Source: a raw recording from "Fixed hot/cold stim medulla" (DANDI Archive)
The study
The authors image live larval zebrafish by two-photon microscopy while the water flowing past them is warmed and cooled, to ask how neurons of the medulla represent hot and cold.

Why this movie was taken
It is one of many planes recorded one after another, each during its own run of about 18 min of the same temperature sequence; nobody chose it for what it shows. The larva is 5 days old, nac -/-; Elavl3-H2B:GCaMP6s. The calcium indicator is nuclear: each small spot is a nucleus, brighter when its neuron is active. One grey panel, a single plane aimed at the medulla (neighbouring regions may be included), 0.893 µm per pixel. 171 frames, 0-1068 s, each a 6.3 s average, so faster events are blurred. Lightly smoothed, fixed contrast, no motion or bleaching correction; focus may drift. Orientation may be rotated or mirrored. Approximate water temperature (°C): 24.7 to 40 s; 20.7 at 85 s; 24 at 116-143 s; 28.1 at 172-204 s; 31 at 230-315 s; down to 21.1 at 424 s and 19.4 at 506 s; 23.9 at 555 s; 25.1 at 634 s; 30 at 672-763 s; 26.0 at 820 s; 24.5 at 880 s; 20 at 933-977 s; 26 at 1015-1031 s; 25.4 at 1057 s; 26.6 at the end.

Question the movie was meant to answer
Does the fluorescence of nuclei in this plane change with water temperature, and if so, which nuclei, where and when?

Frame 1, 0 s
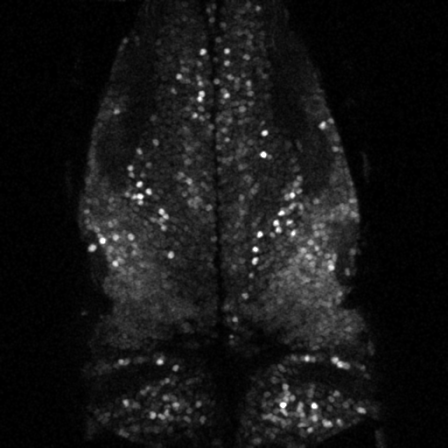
This is the hindbrain of a 5-day-old zebrafish, where medullary neurons receive sensory input, probably including temperature signals relayed from trigeminal and other somatosensory afferents, and pass it to circuits that set swimming. In other larval work, some hindbrain neurons follow warming, others cooling, and some respond mainly to the change itself; this experiment asks which of these appear here as the water cools, warms and cools again. Calcium entering a firing neuron also raises calcium in its nucleus, so H2B:GCaMP6s reports activity cell by cell, but slowly, over seconds.

The medulla tapers away as two mirrored halves along a dark midline, with lateral zones almost free of nuclei that are probably neuropil. At the other end, dense, dim fields of small nuclei are probably cerebellar granule cells, and the paired lobes beyond them are probably midbrain, likely tectum, which puts the head at that end.

At 24.7 °C, before the first cooling, most medullary nuclei are dim, while a sparse set is bright: pairs and clusters beside the midline, and oblique rows on both sides near the cerebellar border. These cells may be firing tonically or simply express more indicator; one frame cannot separate the two, so only changes with temperature will be informative.

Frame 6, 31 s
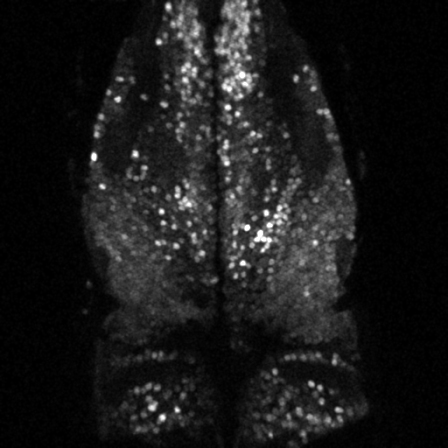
Neurons of the caudal medulla light up together on both sides of the midline by 31 s, after being mostly dim at 25 s. The water is still at 24.7 °C, so a temperature change cannot explain this. A weaker version of the same caudal brightening appeared at 13 s and had faded by 19 s, which suggests bouts of spontaneous activity. A swim or struggle is a likely cause, since caudal hindbrain motor and premotor neurons are recruited together in such bouts, but the tail is not recorded.

The plane also shifts: by 31 s different nuclei occupy the medulla, its lateral edges and the midbrain. Movement would explain that too, and part of the brightening may simply be a new depth coming into focus. The cerebellar fields do not brighten with it, arguing against a general gain in signal.

The oblique rows near the cerebellar border keep bright cells throughout, though not reliably the same ones. Any cooling response must therefore be judged against this spontaneous activity and shifting focus.

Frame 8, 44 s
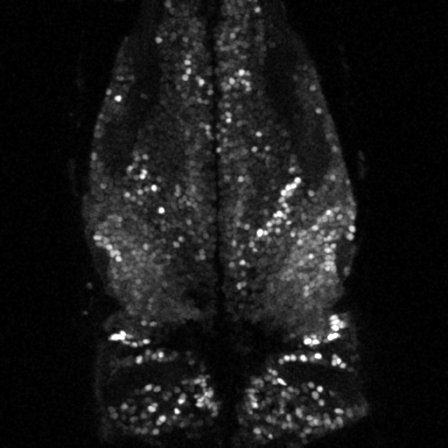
Activity has moved from the caudal medulla to the rostral hindbrain and midbrain. The caudal neurons still glow at 38 s but most are dim by 44 s, so the suspected motor bout appears to be over. Meanwhile, nuclei brighten on both sides along the cerebellum-midbrain border, the lateral cerebellar edges and the facing inner margins of the midbrain lobes. One oblique medullary row also becomes a compact bright line, with no equally strong mirror image.

Cooling is unlikely to have started this: the water holds 24.7 °C until 40 s, and the border cells and inner midbrain margins are already brightening at 38 s. Early cooling could add to the 44 s signal, but this frame cannot show that.

A new depth is a serious alternative for part of it. The medullary mosaic changes and the row re-forms as it looked before the bout. The caudal fall within about one frame does not itself require a shift: a nuclear GCaMP3 halves in about 2 s after firing in cultured cells (PMC4244806), so calcium could largely clear in 6 s. Movement and real activity are probably mixed, so whether these cells track the coming cooling will be more telling.

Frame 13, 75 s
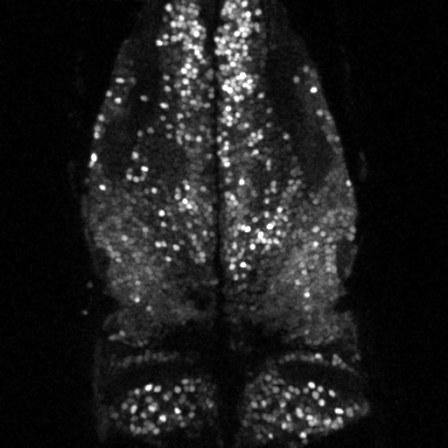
The caudal medulla is recruited again, somewhat more strongly than at 31 s, as the water cools. Neurons on both sides of the midline begin brightening at 69 s and by 75 s many are bright, along with more rostral medial cells, while the cerebellar fields do not join in. Some caudal nuclei look blurred at 69 s, so the larva may have moved, as in a swim or struggle. Cooling may have provoked it, but the similar burst at 31 s came at constant temperature.

Before this, from 50 to 63 s, the mosaic holds steady and the same cerebellum-midbrain border nuclei dim gradually, which is what decaying calcium would do.

A few scattered medullary nuclei behave differently. One, beside the nucleus-poor lateral zone, stays dim until about 56 s, then climbs steadily as the water passes below 23 °C and keeps its climb through the burst. It and similar medial cells are better candidates for cold responses than the burst, though one cooling cannot prove it.

By 75 s the compact oblique line has broken into a different scatter of cells, so a shift in depth probably contributes to the new pattern.

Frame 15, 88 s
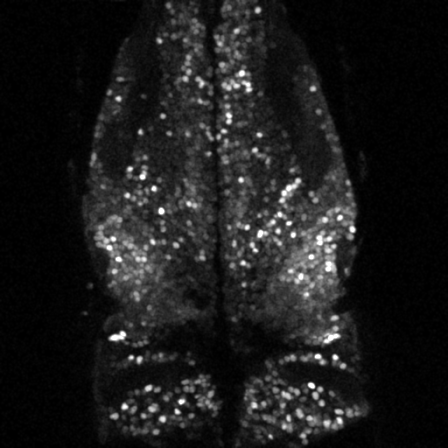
The caudal medulla is winding down while the rostral hindbrain takes over. Its neurons dim progressively through 82 and 88 s while keeping their positions, as expected when firing stops and nuclear calcium clears; one cluster, on one side of the midline, stays bright longer. Meanwhile, the lateral cerebellar fields, the cerebellum-midbrain border nuclei and the medial margins of the midbrain lobes brighten on both sides, and the oblique medullary row re-forms its compact line.

For the border and midbrain margins this repeats the order seen from 31 to 44 s at constant temperature, so they probably follow the suspected motor bout, perhaps through movement-related input or release from inhibition. The lateral cerebellum is less easily explained that way: its nuclei, probably granule cells, are brighter than after the first bout, just as the water reaches its 20.7 °C minimum. Cold may add to it.

The return of the oblique row along with the earlier medullary mosaic suggests that part of the 75 s pattern was another depth. The scattered medullary nucleus that began brightening as the water cooled is still rising at 88 s while the caudal cells fade, which strengthens it as a cold candidate.

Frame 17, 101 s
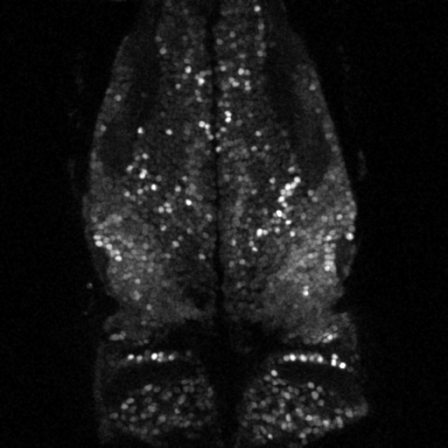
The rostral hindbrain and midbrain are quieting as the water begins to rewarm. Lateral cerebellar nuclei, the cerebellum-midbrain border clusters and much of the midbrain lobes dim through 94 and 101 s, on both sides and largely without changing position, so calcium is probably falling here. The caudal medulla also keeps fading.

The two regions may fade for different reasons. Border nuclei faded similarly from 50 to 63 s without rewarming, so recovery from the suspected bout is sufficient for them. The lateral cerebellum did not fade then; it declines only now, as the cold eases, which is what loss of cold drive would produce. The scattered medullary cold candidate peaks at 94 s, just after the temperature minimum, and has started down by 101 s, consistent with a cold response and slow nuclear calcium.

A thin row of midbrain nuclei facing the cerebellum brightens on both sides. It is returning to the level it held before the 75 s burst, and the rise began before rewarming, so warming is not needed; it may be suppressed during bouts or simply leave the plane with movement.

The oblique medullary row stays bright and compact.

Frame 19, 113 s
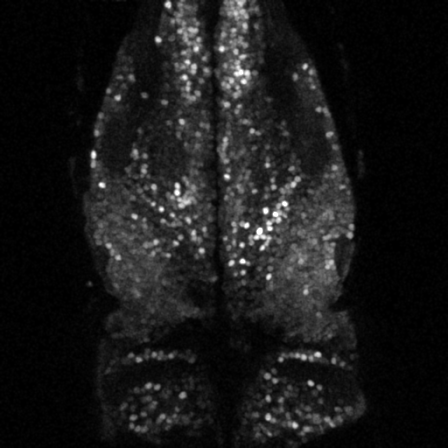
The caudal medulla lights up a third time, now while the water rewarms toward 24 °C. Its neurons begin brightening on both sides of the midline at 107 s and many are bright by 113 s. Similar episodes occurred at constant temperature and during cooling, so temperature direction does not explain them; a recurring motor bout, probably with movement, fits better.

A depth shift clearly contributes. Bright midline pairs and scattered medullary nuclei disappear by 113 s while others appear. At 107 s the tissue looks like a blend of two mosaics, and by 113 s new nuclei line the lateral medulla and a nucleus-poor, probably neuropil zone emerges within one medullary half. The oblique row breaks into a different set of cells, as in the earlier bursts.

The midbrain row dims again with the burst, as it did at 31 and 75 s, so it is tied to these episodes rather than to warming. The medullary nucleus that rose during cooling keeps falling, gradually and over several frames, which fits loss of cold drive better than a sudden change of plane. The midline cells that vanished abruptly cannot be judged until this depth returns.

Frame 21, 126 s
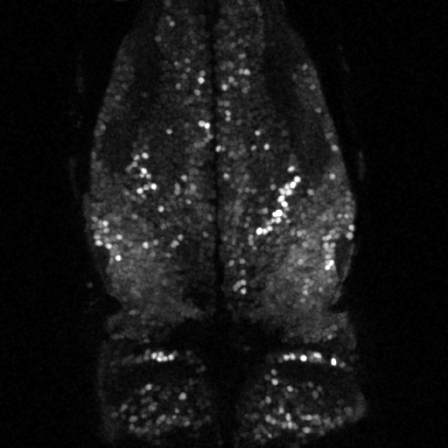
The third caudal episode ends and the earlier rostral pattern comes back, now with the water steady near 24 °C. Caudal medullary neurons lose most of their brightness on both sides by 119 s and dim further by 126 s, while lateral nuclei at the cerebellar edge, the midbrain row and the compact oblique line reappear.

This time there is little sign of an added post-bout response. The lateral cerebellum and the midbrain row regain about the brightness they had at 101 s, before the burst, and the cerebellum-midbrain border nuclei and inner midbrain margins stay dim. The abrupt caudal fall, the loss of bright nuclei along the lateral medulla and the return of midline pairs suggest that the tissue is largely settling back to its earlier depth.

The lateral cerebellum is clearly dimmer than at the cold minimum at 88 s, and the medullary cold candidate has returned to baseline by 119 s. Both therefore agree with the first cooling and rewarming, whereas the caudal bursts do not. One midline pair keeps brightening from 119 to 126 s without further cooling, which weakens a simple cold-response reading for it.

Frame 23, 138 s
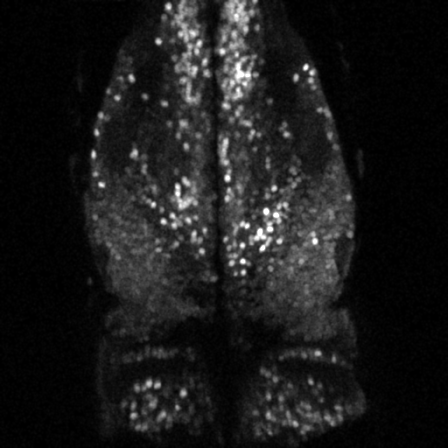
The caudal medulla lights up a fourth time while the water is steady near 24 °C, so no temperature change is needed to trigger these episodes. Caudal neurons on both sides of the midline brighten slightly at 132 s and strongly by 138 s, joined by medial clusters farther rostral; a spontaneous motor bout remains the likely cause.

The plane has also moved to another depth, probably through the same movement. At 132 s the midline pair, compact oblique row and midbrain row are still present, but some medullary nuclei look stretched or doubled. By 138 s the pair is gone, the row is a scatter of other cells, and nuclei again line the lateral medulla, much as at 113 s. The bright lateral cerebellar clusters and the midbrain row fade at the same step.

The fine pattern of nuclei in cerebellum and midbrain changes at this moment as well as in the medulla, and comes to resemble earlier bursts. Alternation between depths could therefore produce part of the caudal-to-rostral sequence, and temperature responses need comparison within matching depths.

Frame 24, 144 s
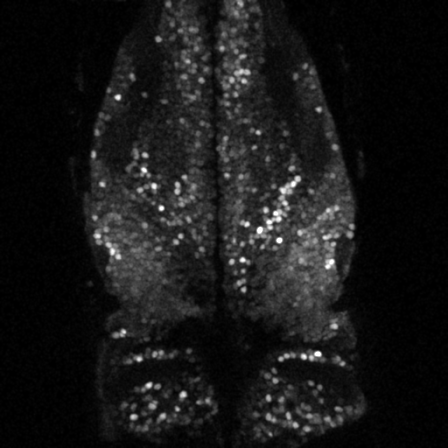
The fourth caudal episode is ending and the rostral pattern is replacing it, as after the earlier bouts. Caudal medullary neurons dim sharply on both sides, a few staying bright on one side of the midline, and the medial clusters farther rostral fade too. Meanwhile nuclei brighten at the lateral cerebellar edges, and modestly at the cerebellum-midbrain border and inner midbrain margins, and the oblique medullary row becomes compact again. The water is only just leaving 24 °C, so warming is unlikely to have caused this, though it will now overlap with whatever these cells do next.

The smeared chains of nuclei in the caudal medulla at 138 s are now mostly separate round spots, suggesting movement has stopped. Refocusing probably sharpens the caudal drop. Several lateral medullary nuclei keep their places, so the tissue seems partway back.

The midbrain row and lateral cerebellum also regain only what they had at 132 s. The midbrain mosaic changes strongly across the burst and back, so their one-frame dip could be depth alone. The border clusters and midbrain margins, which rise above their pre-burst level, are the better evidence for real post-bout activity here.

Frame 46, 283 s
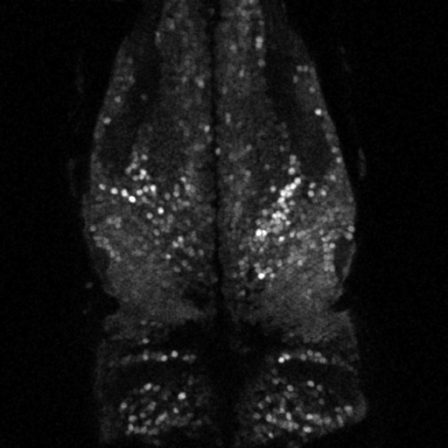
Warming switches on a small set of rostral hindbrain neurons. A short chain of nuclei near its lateral edge, on the side opposite the compact oblique row, was dim through the first cooling, rewarming and all four bursts. Its most medial member brightens at 195-201 s, after the water has been near 28 °C for some 25 s; the rest follow as it reaches 31 °C, and all are bright by 239 s and still bright at 283 s. One medial nucleus beside the cerebellum shows the same course, about fourfold brighter than baseline by 251 s. A smaller group in roughly the mirror position peaks near 251 s and has begun to sag by 283 s in steady heat, as adaptation would give.

Other regions go the opposite way. The caudal medulla stays near its quiet level without a strong burst, and the lateral cerebellum dims on both sides below its 24 °C level.

The oblique row dims briefly at 170 s and is compact and bright from 201 s; since it was also bright near 21 °C, it probably is not simply warm-tuned. Some medullary nuclei vanish at 188 s and new ones appear near the midline later, so depth changed again, but the gradual rise in fixed places favours real warm responses. Whether they fade on cooling is the critical test.

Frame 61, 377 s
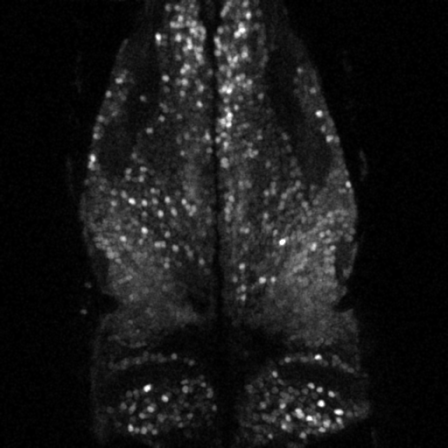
Cooling turns down the warm-plateau neurons, and the caudal medulla is recruited again. The lateral chain, its weaker mirror group and the medial nucleus beside the cerebellum stay bright while the water is near 31 °C, though the mirror group has already sagged. They then decline in steps: most chain cells and the medial nucleus have lost about half their rise by 357-370 s, at 28-26.6 °C, while the chain's most medial cell is still bright at 377 s. This gradual, staggered fall in fixed places passes the test set by warming, and makes warm responses likely, with a lag expected from slow tissue cooling and slow nuclear calcium.

The oblique row collapses faster, between 339 and 358 s, as the medullary mosaic changes, so depth probably contributes there.

From 358 s caudal neurons brighten on both sides, most densely along one side of the midline, and build to 377 s rather than flashing for one or two frames as before. New nuclei line the lateral medulla, as in earlier bursts. Cooling may be sustaining this activity, or bouts may repeat. The inner midbrain margins and, more weakly, the lateral cerebellum have begun to brighten too, while the water is still 26 °C.

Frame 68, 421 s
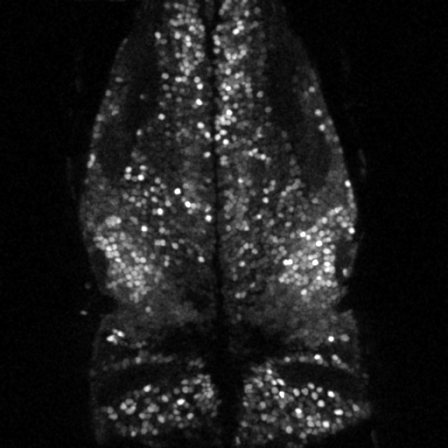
The cerebellum is now strongly recruited as cooling nears its end, while the caudal medulla stays active. Caudal neurons fade through 383 and 390 s, as after earlier bursts, then brighten again on both sides at 396 s. A solitary bright medullary nucleus near the cerebellum disappears between 390 and 402 s, and a partly re-formed oblique row scatters, so the depth probably shifted then.

From 402 to 421 s the mosaic holds well, yet lateral cerebellar nuclei, probably granule cells, keep brightening on both sides, ending brighter than after any earlier bout. Clusters at the cerebellum-midbrain border follow, and the medial midbrain margins climb steadily. Calcium is therefore rising here, rather than refocusing alone.

Earlier post-bout sequences brightened some of the same regions, but the rise now builds over about a minute as the water falls from 26 to 21 °C, and the caudal medulla fades little meanwhile. Cooling is probably driving or sustaining it, with repeated bouts still possible. The medullary nucleus beside the lateral nucleus-poor zone, silent since the first rewarming, also climbs from about 396 s, its second rise with cooling. A short midline string that is bright by 402 s is a weaker cold candidate.

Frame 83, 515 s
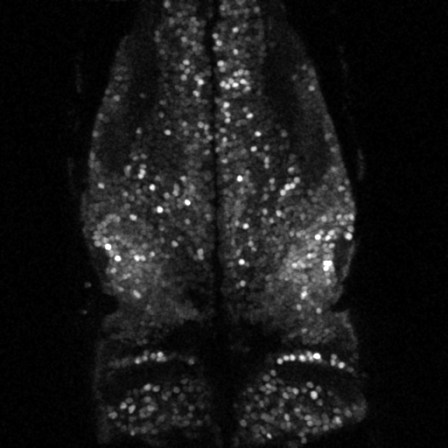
The lateral cerebellum stays bright for as long as the water stays cold, while other parts of the surge fade. Cerebellum-midbrain border clusters and medial midbrain margins peak near 427 s and largely fade by 452-465 s, although the water is still drifting down to 19.4 °C; decay after a bout, or a response to the temperature change itself, would both fit. Lateral cerebellar nuclei settle only slightly from their 427-452 s peak, dipping whenever the caudal cells flare, and at 515 s remain well above their level at 24 °C and on the hot plateau. Sustained cold drive is the simplest explanation.

Caudal medullary neurons also remain elevated throughout, with fluctuations at 465, 490 and 503 s, so bouts probably recur in the cold on a raised background. A compact caudal group on one side of the midline stays especially bright, and is still so at 515 s as most caudal neurons dim, making it a new cold candidate. The scattered medullary cold cell peaks at 458 s and then slowly declines.

The midline string vanishes by 465 s, probably with a small depth shift, and cannot be judged further. The oblique row is only partly restored, weaker than at warmer temperatures.

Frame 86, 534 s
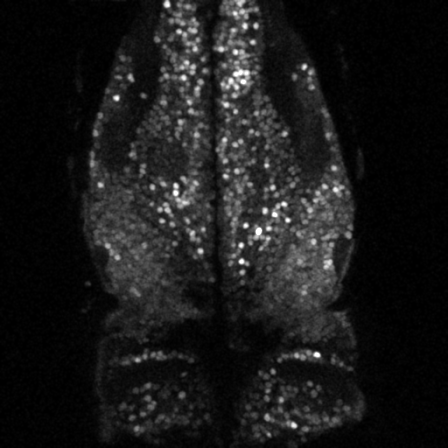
The caudal medulla is recruited again, now as the water rewarms from its 19.4 °C minimum. Its neurons brighten modestly on both sides at 521 s, look blurred and dimmer at 528 s, and are widely bright by 534 s. Streaked nuclei beside the midline at 528 s suggest movement, so another motor bout is likely. This burst also comes with the familiar depth change: by 534 s the oblique row has given way to other cells and nuclei line the medulla's lateral margins, which exaggerates the apparent recruitment.

The cold-linked cells go the other way. Lateral cerebellar nuclei dim from 521 s, while several medullary nuclei still hold position, so falling calcium explains at least that first step, and the solitary medullary cold cell also declines.

The compact caudal group is bright with its neighbours at 521 s, but then dims through 528 and 534 s while the caudal medulla as a whole becomes brighter. It is still visible at 534 s because the water is only 22 °C and calcium clears slowly. This divergence supports a cold contribution to the group, though the depth change makes the comparison imperfect.

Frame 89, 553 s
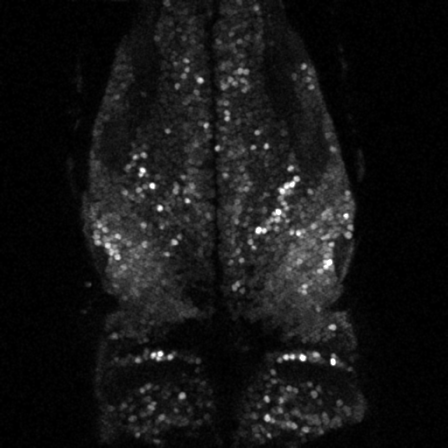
The medulla is settling after its latest burst, and the usual quiet pattern is returning while the water warms to about 23.9 °C. Caudal neurons dim on both sides through 540, 547 and 553 s, whereas lateral cerebellar nuclei and the midbrain row brighten, most clearly by 553 s. The cerebellum regains only about the level it had at 24 °C before the first warming, well below its level in the cold, so the rise is probably the end of the dip that accompanies each burst rather than a new response.

Depth contributes again, apparently shifting back gradually, perhaps as the tissue relaxes after movement. At 547 s the compact oblique row and a looser chain on the opposite side are already emerging while a bright medullary pair from 534 s is still visible; by 553 s that pair has faded, the lateral medullary margins have lost nuclei, and new midline pairs appear.

The compact caudal group is still visible at 547 s, then dims in place. Slow calcium clearance after the bout could contribute, but it had begun to fall before the burst ended. With the solitary medullary cold cell back at baseline by 540 s, loss of cold drive is a reasonable explanation for both.

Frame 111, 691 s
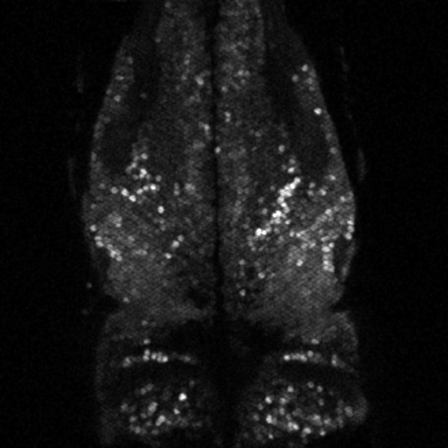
Warming to 30 °C switches the warm-responsive neurons back on. The lateral chain opposite the oblique row and the medial nucleus beside the cerebellum stay at baseline through 553-660 s, including several bursts, then brighten between 672 and 691 s, once the water passes about 29 °C; a smaller mirror group joins them. These are the same positions as in the first warming, so the response repeats. The lateral cerebellum dims on both sides over the same ramp, as it did then.

Movement remains a confound for other cells: at 647 and 666 s medullary nuclei are streaked along the body axis and a broader population glows around both oblique rows. The chain does not brighten at those moments, which argues against movement causing its rise.

Earlier, the caudal medulla bursts at 565 and, more strongly, at 584-590 s, with the water steady near 24 °C. Directly after the second burst, at 597 s, cerebellum-midbrain border clusters flare on both sides and the inner midbrain margins brighten, then decay in a stable mosaic by 622 s. This repeats the order seen at 31-44 s without a large temperature change, so these cells are probably linked to some bouts rather than to temperature.

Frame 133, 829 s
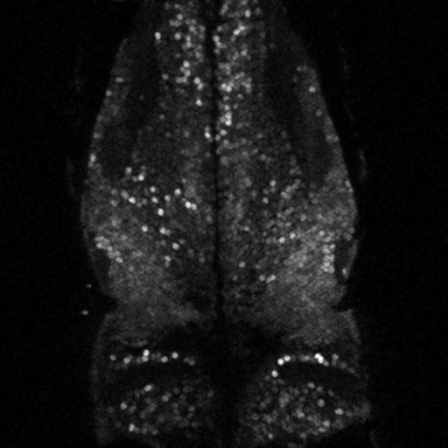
The warm-responsive neurons hold through the second hot plateau and decline as the water cools, while the oblique row breaks up earlier. From 691 to 735 s, at 30 °C, the lateral chain, its mirror group and the medial nucleus beside the cerebellum reach about the brightness of the first plateau, and the oblique row stays intensely bright. The mirror group sags within the plateau, as it did before.

The oblique row thins from 747 s, while the water is still 30 °C, and is mostly dim by 798 s after partly re-forming at 785 s. The midline mosaic changes at the same time, so movement and depth probably contribute, and cooling cannot have started it.

The chain and medial nucleus instead fall gradually through 790-829 s. By 829 s, near 26 °C, most have lost more than half their rise, but the chain's most medial cell is still bright. It was also still bright at 26 °C in the first cooling, so this lag repeats and does not count against warm tuning.

Caudal medullary neurons are raised from 791 s and remain so, probably another bout or bouts, and the lateral cerebellum begins to brighten again. The midbrain row also returns by 829 s.

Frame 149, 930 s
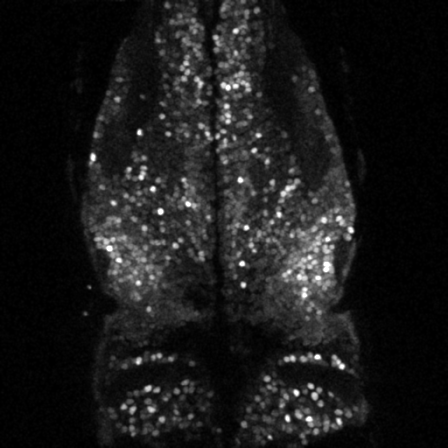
Cooling below 24.5 °C again recruits the cold-linked cells: lateral cerebellum, caudal medulla and scattered medial medullary nuclei rise together. Caudal neurons fade through 880 s, while the midbrain row and cerebellar edge brighten and the oblique row re-forms more weakly than before. A caudal burst at 904 s briefly dims the cerebellum; from 911 s medullary and midbrain neurons are bright on both sides, and by 930 s many lateral cerebellar nuclei, probably granule cells, have joined.

Some cells swap between 880 and 911 s, so depth contributes. But the mosaic holds from 911 to 930 s while the cerebellum keeps brightening, and its level at 930 s is well above the quiet frames at 24.5 °C, favouring a real calcium rise. The inner midbrain margins have begun to follow.

Lateral cerebellum has now brightened in every cooling, and dimmed with every rewarming and on both hot plateaus. The solitary medullary nucleus beside the lateral nucleus-poor zone also rises for the third time, from about 879 s, having been silent at every temperature near or above 24 °C otherwise. Bouts provoked by cold could contribute to the cerebellar signal, but they do not explain that cell, which ignores the bursts at warmer temperatures.

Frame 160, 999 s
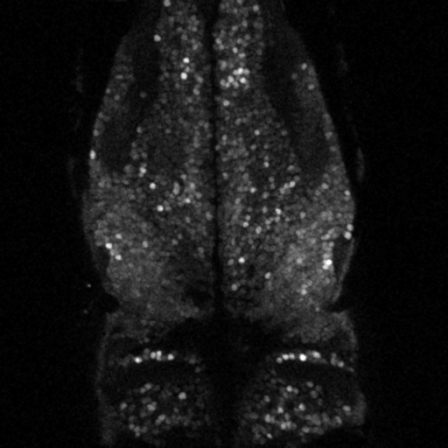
In steady cold near 20 °C the caudal medulla and lateral cerebellum trade activity on top of a raised level. Lateral cerebellar nuclei, probably granule cells, dim on both sides from 936 to 955 s as caudal neurons brighten further; by 967 s the caudal neurons have faded while the cerebellum and the oblique row brighten again. The same medial nuclei hold position throughout, so depth alternation is unlikely to explain all of this handover. Because temperature is steady, bout-linked drive or suppression probably sets these fluctuations. They do not cancel the cold response: even at its 955 s dip the cerebellum is no dimmer than in quiet frames at 24.5 °C.

The inner midbrain margins peak near 942-948 s and fade while the cold continues, as in the second cold period, so they are not sustained by cold alone.

From 980 to 999 s the cerebellum dims again as rewarming begins, and the solitary medullary cold cell falls steeply with it, loss of cold drive being the likeliest cause. By 999 s the oblique row and many midbrain nuclei are dim too, but a caudal burst at 992 s came with a changed midline mosaic, so a depth shift probably exaggerates that quieting.

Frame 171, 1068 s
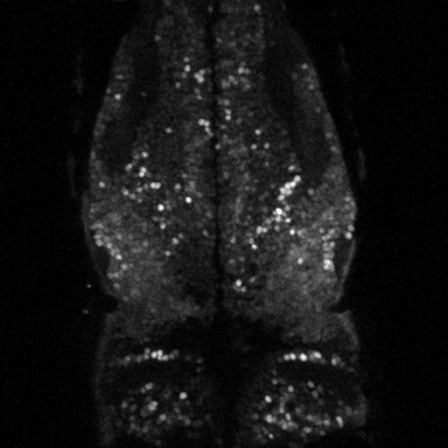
The movie ends with the cold-linked cells quiet again and caudal bursts recurring in mild warmth. The lateral cerebellum falls to its lowest level since the hot plateau by 1011 s, as the water rewarms past 25 °C, then settles near its usual 24-26 °C level; the solitary medullary cold cell is silent from about 1005 s. The warm chain stays near baseline at 26 °C, apart from a small rise around 1043 s, as expected if it needs about 28 °C or more.

Caudal neurons burst at 1011, 1030 and 1055 s without matching temperature changes, and nuclei smeared along the body axis at 1024 s suggest movement. The mosaics at 1011 and 1030 s resemble each other closely, and those at 1043 and 1068 s, with the midline pair and compact oblique row, resemble each other too. At 1055 s a third mosaic appears, so the tissue is not simply switching between two depths. Part of each burst is therefore a change of plane, though the caudal cells do brighten substantially between 1005 and 1011 s in a partly matching mosaic.

The oblique row and lateral cerebellar edges dim modestly between 1043 and 1068 s, with little temperature change.

